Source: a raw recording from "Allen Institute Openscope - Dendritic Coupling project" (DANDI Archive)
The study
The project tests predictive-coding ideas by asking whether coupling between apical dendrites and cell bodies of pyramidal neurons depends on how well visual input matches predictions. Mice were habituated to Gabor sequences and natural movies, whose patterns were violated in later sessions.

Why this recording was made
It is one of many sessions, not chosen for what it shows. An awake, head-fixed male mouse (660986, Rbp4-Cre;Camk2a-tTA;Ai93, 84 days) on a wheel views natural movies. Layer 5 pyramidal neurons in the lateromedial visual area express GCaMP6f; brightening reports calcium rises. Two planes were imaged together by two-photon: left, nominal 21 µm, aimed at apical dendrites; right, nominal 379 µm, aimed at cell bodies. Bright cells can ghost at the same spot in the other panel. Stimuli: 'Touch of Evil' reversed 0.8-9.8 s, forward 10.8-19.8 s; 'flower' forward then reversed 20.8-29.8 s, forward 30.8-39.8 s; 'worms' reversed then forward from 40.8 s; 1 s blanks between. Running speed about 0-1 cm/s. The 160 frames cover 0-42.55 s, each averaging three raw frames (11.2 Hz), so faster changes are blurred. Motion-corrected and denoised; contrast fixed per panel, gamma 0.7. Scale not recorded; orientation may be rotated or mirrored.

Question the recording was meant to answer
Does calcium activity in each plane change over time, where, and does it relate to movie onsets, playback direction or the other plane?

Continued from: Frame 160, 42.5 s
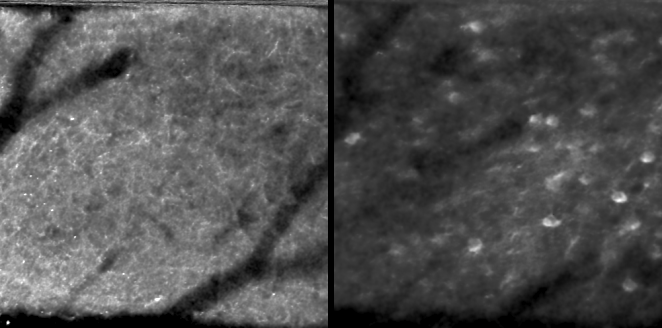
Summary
Layer 5 pyramidal neurons gather local and feedforward input near the soma and much feedback input in the apical tuft. Back-propagated spikes and tuft calcium spikes can link the two compartments. Here a small, changing subset of neurons fires while most somata stay near baseline. A dendrite at soma depth surges at 0.5 s, before any movie. Several somata and short tuft lengths join by 4.0 to 4.3 s, and more tuft branches by 4.8 s. At 5.9 s a forked tuft fills across its branches and is nearly clear by 6.7 s, which suggests a regenerative or back-propagated event. A scattered tuft pattern peaks at 7.8 s and recurs almost exactly at 27.0 s, in another movie. Forward 'Touch of Evil' brings somatic bursts (11.2, 14.5 s) with small tuft events, then a broad one at 19.3 s. During the 'flower' movies, further tuft events occur at 21.9, 28.1, 31.8, 32.4, 34.5, 35.3 and 37.7 to 38.5 s. After a lull, 'worms' onset brings a diffuse rise and one brief somatic burst at 42.0 s.

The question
The movie answers partly. Calcium clearly changes in both planes: tuft branches show events lasting roughly a second or less, while individual somata often stay bright longer. Diffuse fluorescence in both planes rises after four of the five onsets, starting within about half a second and peaking 1.0 to 1.4 s in; it changes less inside vessels and builds too slowly for stray screen light. Similar rises occur in other sessions and another mouse, but also mid-movie and in the 30.5 s blank. Three somata rise together 1 to 2 s into both forward 'flower' presentations and at no other time, which favours scene content or a 'flower' onset response. Neither playback direction has exclusive activity, and too few repeats exist to test a preference. The planes share slow diffuse changes, but discrete events sometimes coincide (5.9, 7.8, 32.4 s) and sometimes diverge (14.5 s soma only; 27.0 s tuft without the 7.8 s somata). No dendrite can be traced between planes, so coupling is untested.

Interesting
1. Two adjacent somata fire independently: one bursts at 5.9 s, the other at 11.2, 21.9, 30.5 and 31.8 s. They may receive different inputs or belong to different layer 5 subtypes. Independence is fairly sure. The second cell and two others repeat in forward 'flower', but the blank event shows it can also fire without a movie. Many randomised repeats and retrograde labelling of projection targets would test this.

2. The same set of separated tuft branches fires at 7.5 to 7.8 s and again at 27.0 to 27.3 s. One neuron's tuft is the simplest reading, since branches of one tuft usually rise together in V1 (PMC6974354); a fixed group of neurons is possible. The soma that burst with it at 7.8 s is silent at 27.0 s and bursts without it at 14.5 s, so coincidence had suggested the wrong partner. The repeat is clear, its owner unknown. Sparse labelling with volumetric imaging would find it.

3. A process at soma depth flashes at 1.3 to 1.6 s while the nearby soma rises only slightly, and it barely changes when that soma bursts at 26.5 s. It probably belongs to another cell, though a local dendritic spike is possible. Confidence is low. Reconstructing the process and imaging it with its own soma, with and without NMDA-receptor block, would test it.

